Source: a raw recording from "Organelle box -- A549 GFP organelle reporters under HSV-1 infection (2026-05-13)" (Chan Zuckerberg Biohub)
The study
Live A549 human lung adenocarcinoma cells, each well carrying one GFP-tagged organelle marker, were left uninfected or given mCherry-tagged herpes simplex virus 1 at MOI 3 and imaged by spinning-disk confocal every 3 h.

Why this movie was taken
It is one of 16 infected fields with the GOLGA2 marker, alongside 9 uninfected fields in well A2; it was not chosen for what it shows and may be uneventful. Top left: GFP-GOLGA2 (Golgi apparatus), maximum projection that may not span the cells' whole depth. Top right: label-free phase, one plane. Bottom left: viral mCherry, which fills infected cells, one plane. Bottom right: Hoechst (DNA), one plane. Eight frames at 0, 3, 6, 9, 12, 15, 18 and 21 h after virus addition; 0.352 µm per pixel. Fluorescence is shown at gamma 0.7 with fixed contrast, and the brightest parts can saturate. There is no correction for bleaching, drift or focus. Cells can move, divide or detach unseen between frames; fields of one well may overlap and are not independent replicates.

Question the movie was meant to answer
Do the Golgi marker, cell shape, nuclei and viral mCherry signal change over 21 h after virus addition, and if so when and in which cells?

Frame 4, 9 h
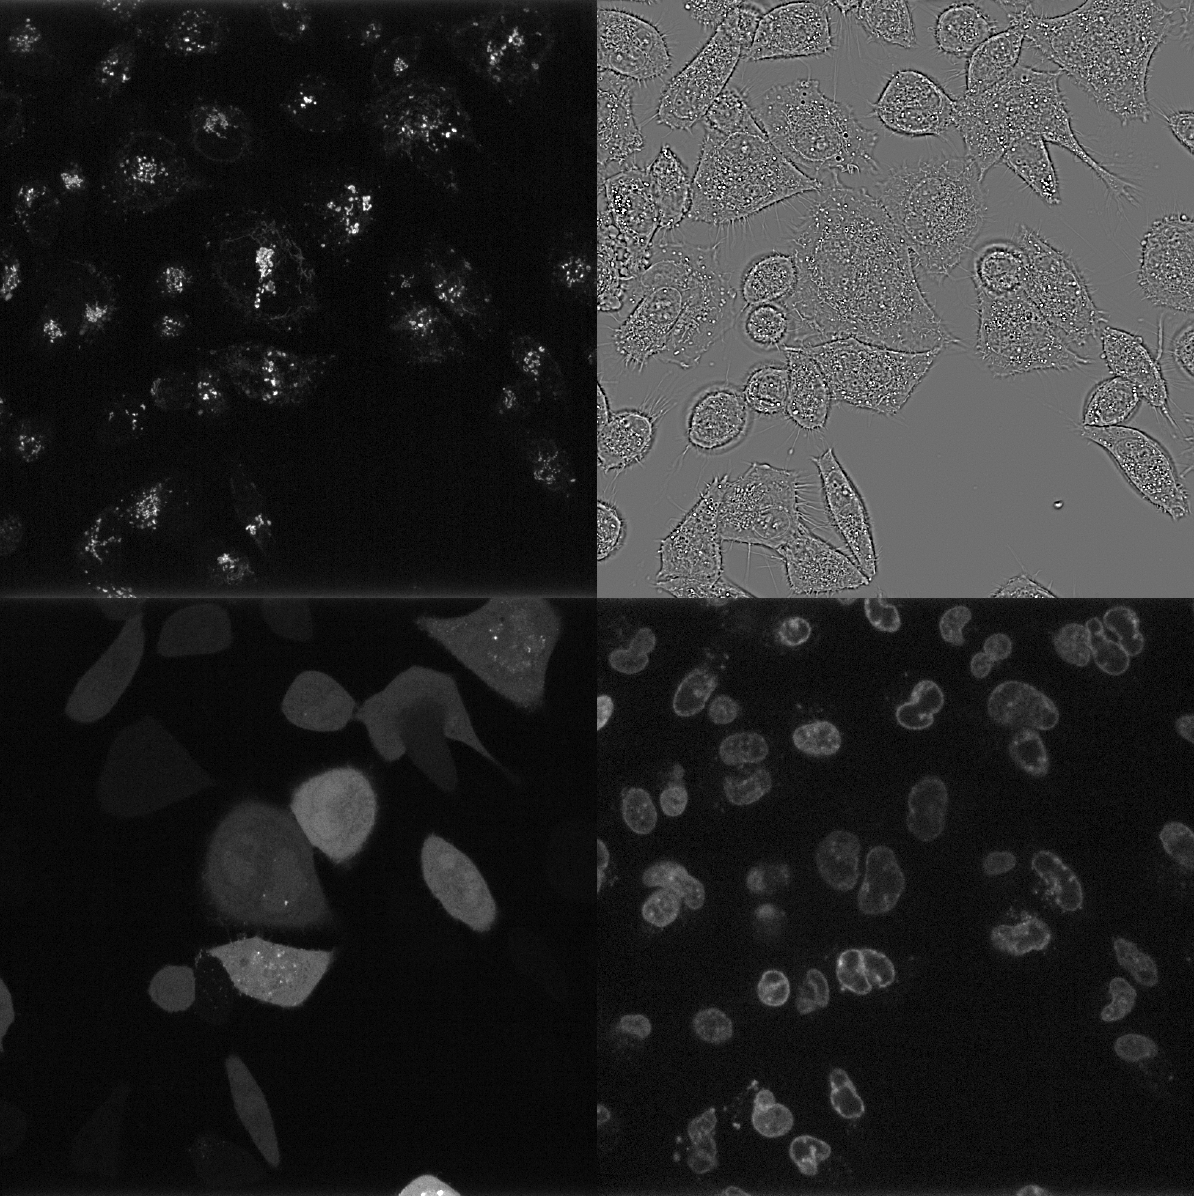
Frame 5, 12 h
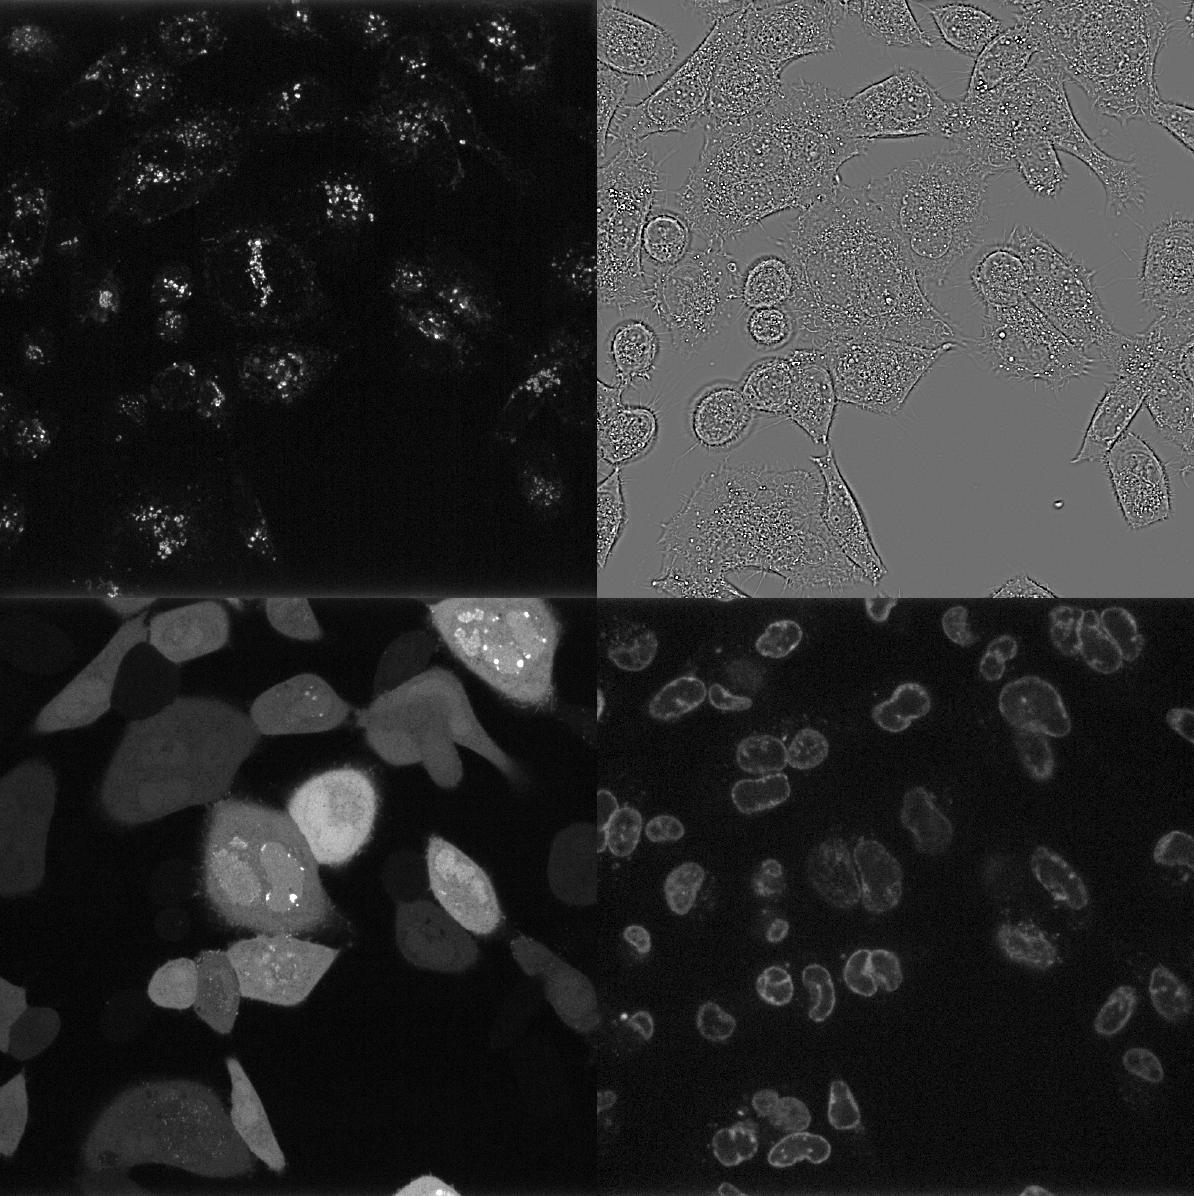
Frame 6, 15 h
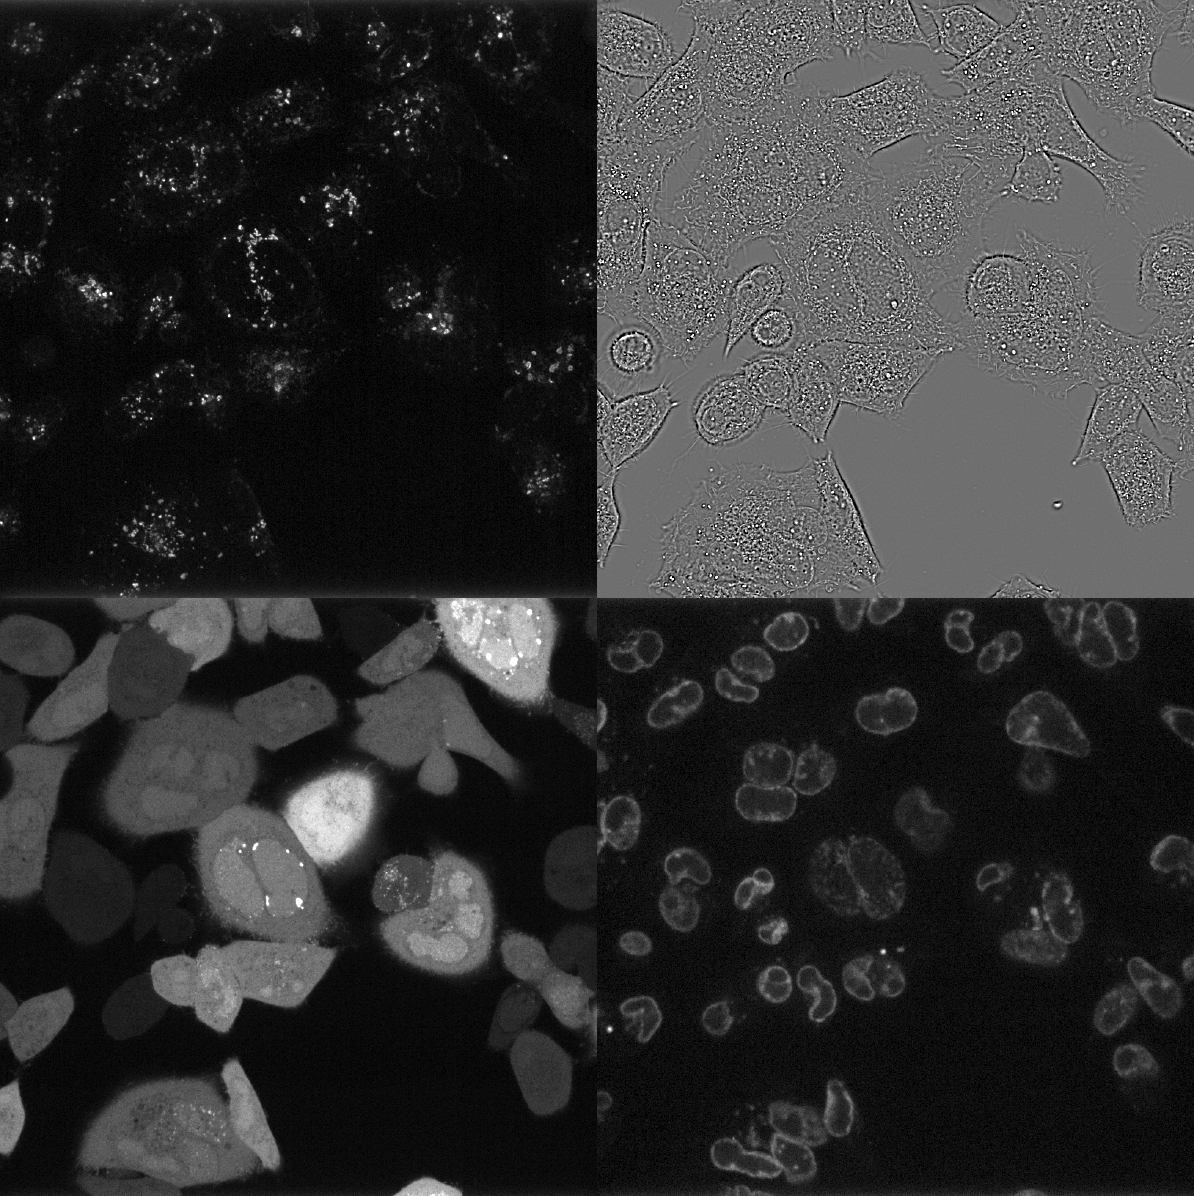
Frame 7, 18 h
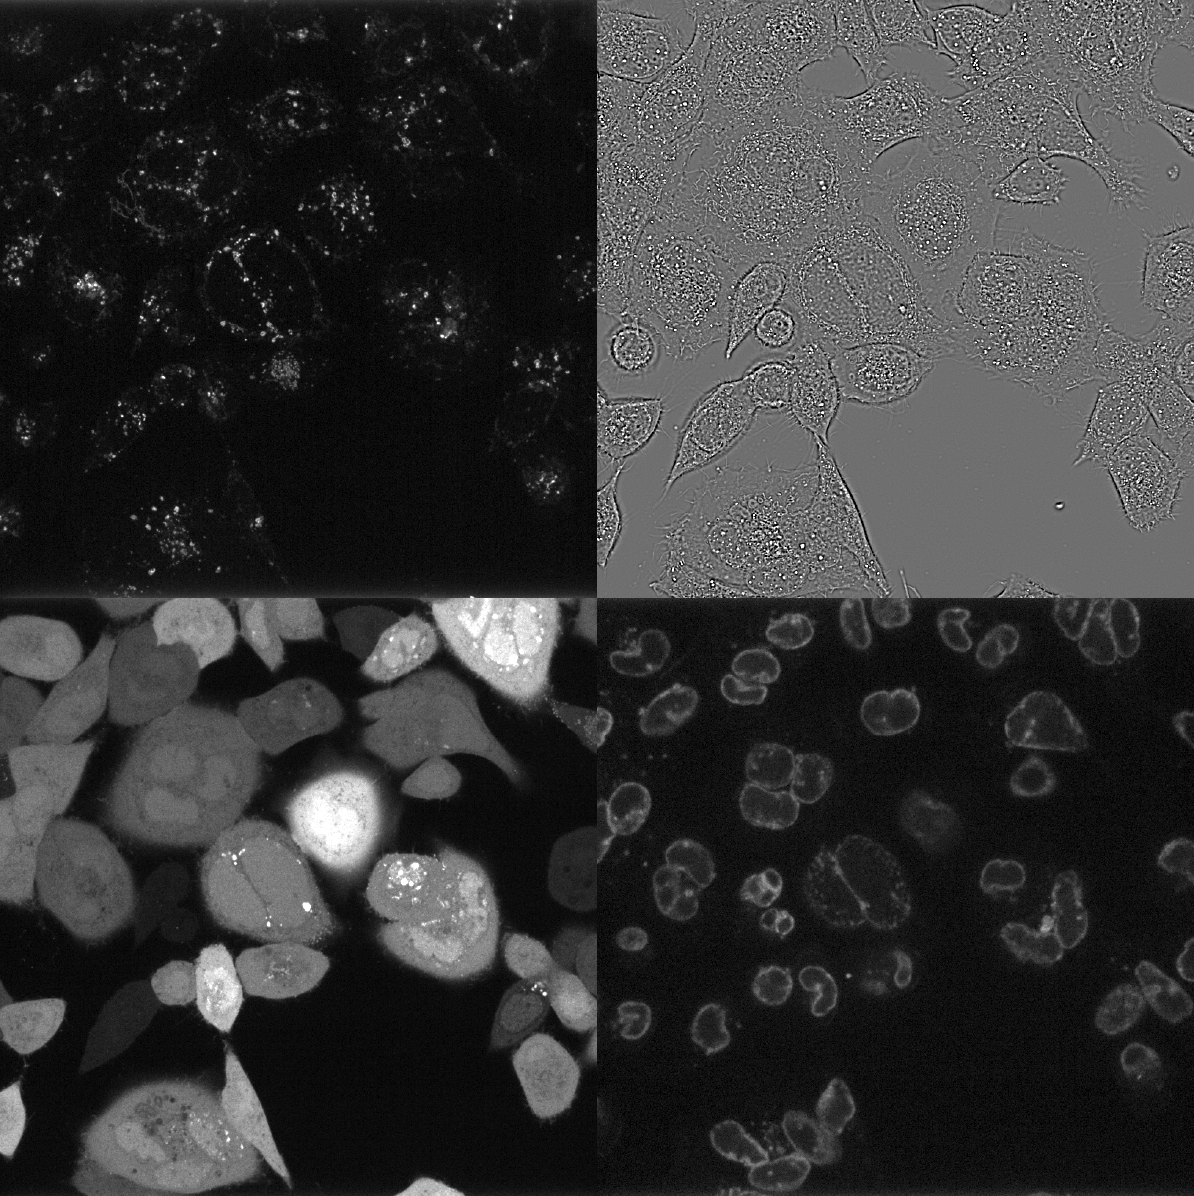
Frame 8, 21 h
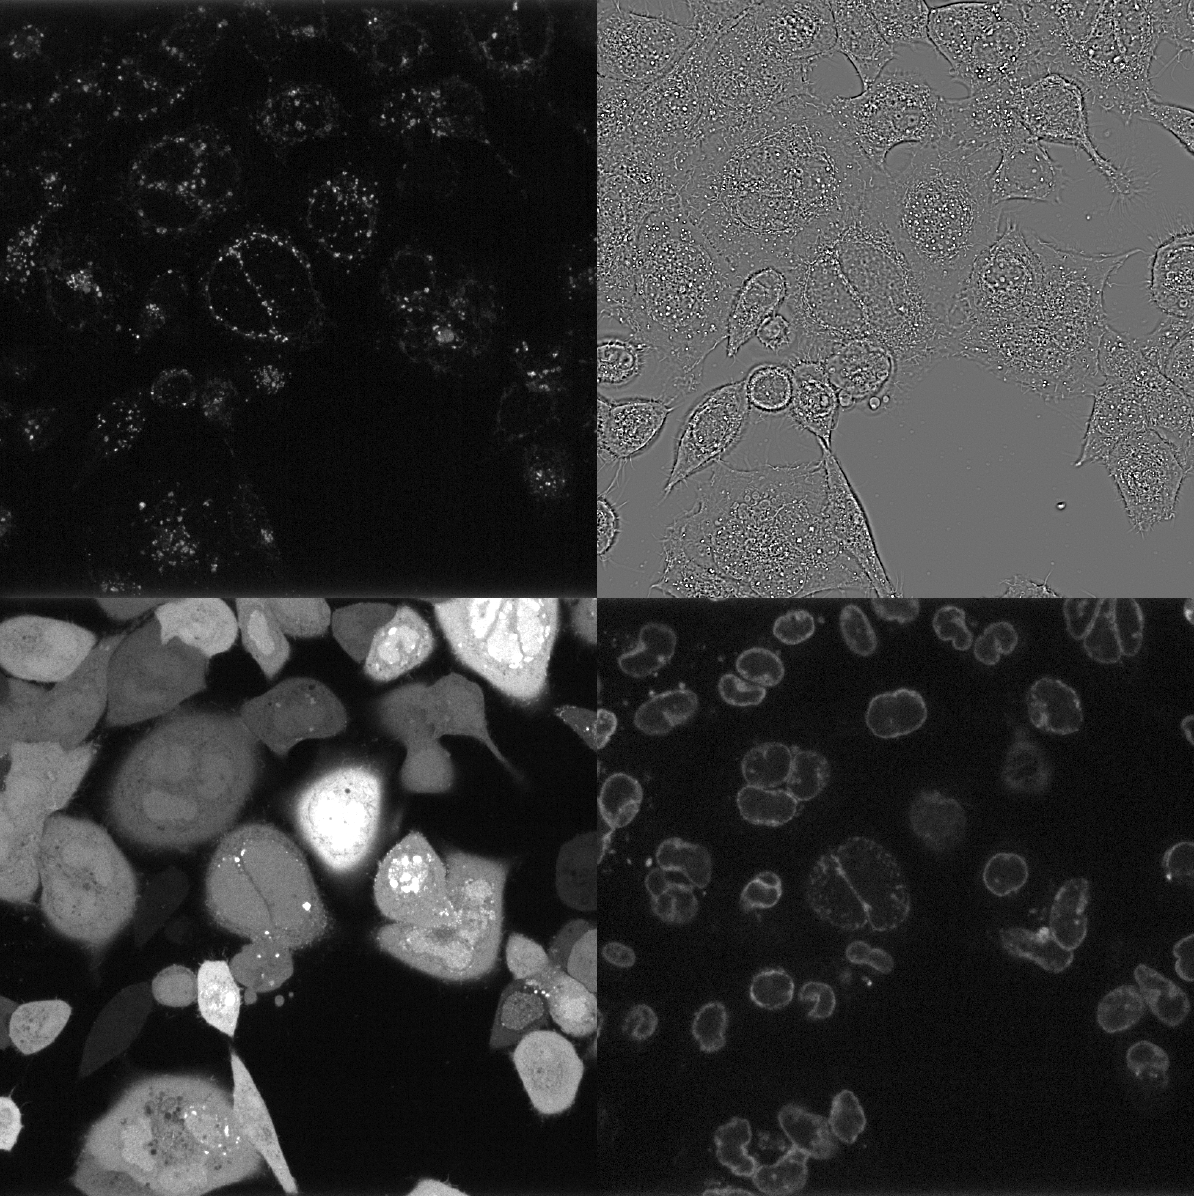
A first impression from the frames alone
The strongest expresser touches a syncytium without fusing, while very faint cells fuse early. Seen: one of the brightest cells touches the central syncytium from 9 h to at least 15 h, yet keeps a sharp mCherry step and one cell outline to 21 h. The upper-left cells fuse by 9-12 h when mCherry is barely detectable. Established: fusion needs viral glycoproteins on one membrane and a suitable receptor on the other, and infected cells can lose surface receptor and resist superinfection. Inference: fusion may be favoured between an early infected cell and a receptor-bearing neighbour, with a highly infected cell becoming a poor partner. Sharing cytoplasm also dilutes mCherry, so low level can be a result of fusion as well as a precondition.

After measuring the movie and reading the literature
A bright infected cell that did not fuse
In this herpes infection one of the brightest cells sat against a fused neighbour for hours without fusing, but six fusions picked out in four fields of the same well each joined a brighter cell to a dimmer one, so high brightness does not by itself prevent fusion.

Not tested, and first: receptor and viral glycoprotein were not imaged, contact in depth cannot be seen in one plane, and my automatic census of touching pairs was too unreliable to give fusion rates. What follows is about single cells, not about cause.

When herpes simplex virus makes cells fuse, who fuses with whom? The first reader saw a very bright infected cell resting against a fused neighbour without joining it, while faint cells had already merged, and suggested that heavily infected cells become poor partners.

The observation stands. The bright cell ranked second or third at 9-15 h and first at 18-21 h, and was 1.9 to 3.1 times brighter than the central body. At 9, 12 and 15 h mCherry steps from one to the other with no gap; by 21 h they are parting. The central body arose by 9 h when a faint cell joined one at background, and the upper-left body took in a third nucleus's cell between 9 and 12 h at very low signal.

The idea that high infection prevents fusion meets counterexamples. Six hand-checked fusions across four fields each joined a brighter cell to a dimmer one, and two involved one of the three brightest cells in the field. One is a short distance away: a cell at 0.490 fused with a neighbour at 0.083. In B15 an unfused pair was equally bright at 9 and 12 h across a sharp line and diverged only later, and the dimmer upper-left and central syncytia abut from 15 h without mixing.

Some results lean the other way. The bright cell was already twice as bright as the central cell at 6 h, so dilution by fusion did not start the contrast. Each field keeps at least one very bright cell separate from a touching dimmer cell. Every counted fusion had a dim partner, which fits the need for a receptor-bearing one; but fusion between equals is nearly invisible here, so that selection alone could give it. A tendency remains possible.

Could processing produce this? mCherry is one plane, not a projection or average; reduced size can hide thin gaps, and clipping affects 18-21 h, but the step at 9 h is unclipped. Three-hour frames and one plane could make overlap look like contact or levelling. Uninfected cells also show paired nuclei.

There is no source paper. Loss of nectin-1 in infected cells and mutant-dependent partner preference are in print (PMC5962101); the strain here is unstated. What is new is anecdotal, and interest is low.

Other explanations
1. Receptor loss makes a highly infected cell a poor partner, as a tendency and not a rule (about 25%). For: late bright cells left separate in 4 of 4 fields by eye; all 6 counted fusions had a dimmer partner; nectin-1 loss is reported (PMC5962101). Against: 2 top-three cells fused. The half of the idea that needs a receptor-bearing partner is untested, not refuted: equal-brightness fusions are nearly invisible to this method.

2. No true membrane contact in depth (about 10%). For: single plane; the pair separates by 21 h. Against: no dip at 9-15 h and apposed edges in phase.

3. Display, clipping or bleed makes a false step (under 3%). Against: sharp at 9 h with nothing clipped.

4. The faint early fusions are pre-existing binucleate cells (about 2% as full explanation). For: paired nuclei in uninfected A6; the first two upper-left nuclei could be this. Against: the third upper-left and left central nuclei were outside the mCherry compartment one frame earlier.

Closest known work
Nearest, PMC5962101 (opened in passages): says fusion is rare in HSV-1 infection; gB-syncytial mutant cells prefer uninfected neighbours, while gK-syncytial and salubrinal-treated cells prefer infected ones; HSV-1 down-regulates nectin-1 in infected cells. Same: partner preference by infection state. Different: mainly Vero cultures scored as populations, no pairs followed by reporter level. Left as new: only single-cell anecdotes in A549 cells, no new principle.

PMC4810564 (opened in passages): early superinfection exclusion that does not need gD; its introduction says gD can block entry and cause receptor endocytosis. Concerns virus entry, not cell fusion.

PMC8472851 and PMC13556964, both opened in passages: reviews of fusion machinery and syncytial HSV-1; no live pair data in the passages read.

PMC1779275 (opened in passages): syncytial strain ANG path and receptor use in CHO cells; not expression level.

PMC5676043 and PMC5671993 (abstracts only): cell-to-cell variability of HSV-1 gene expression; no fusion in the abstracts.

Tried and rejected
Automatic pair census: 480 candidate touching pair-steps with at least 1.3-fold contrast in 4 infected fields, 350 still distinct 3 h later, 75 called as one compartment. Most "fused" calls were wrong on inspection, and the rest include false regions, so it was used only to find candidates. Unfused pairs had bright brighter-partners (3, 37, 107, 203 by rank quartile, dim to bright). This leans towards the first reader's idea, but taking the brighter of two and requiring contrast also produces it; no matched fused set exists to compare.

Dilution as the origin of the main contrast: rejected as the full cause, because the 2-fold difference was there at 6 h.

Summed mCherry of the right cluster rose 1994 to 3656 from 12 to 15 h (1.8-fold, third cell in the mask) while the unfused cell's median rose 1.6-fold: compatible with mixing plus synthesis, does not prove it.

Region growing leaked for the syncytia and was dropped. The B14 lower pair (80,540) was left out as doubtful because the cells may overlap. Two counted fusions (B14 15-21 h and B15) levelled over two intervals, with a residual 1.3- and 1.6-fold step at 18 h, so a slow or narrow opening, or overlap, is possible there.

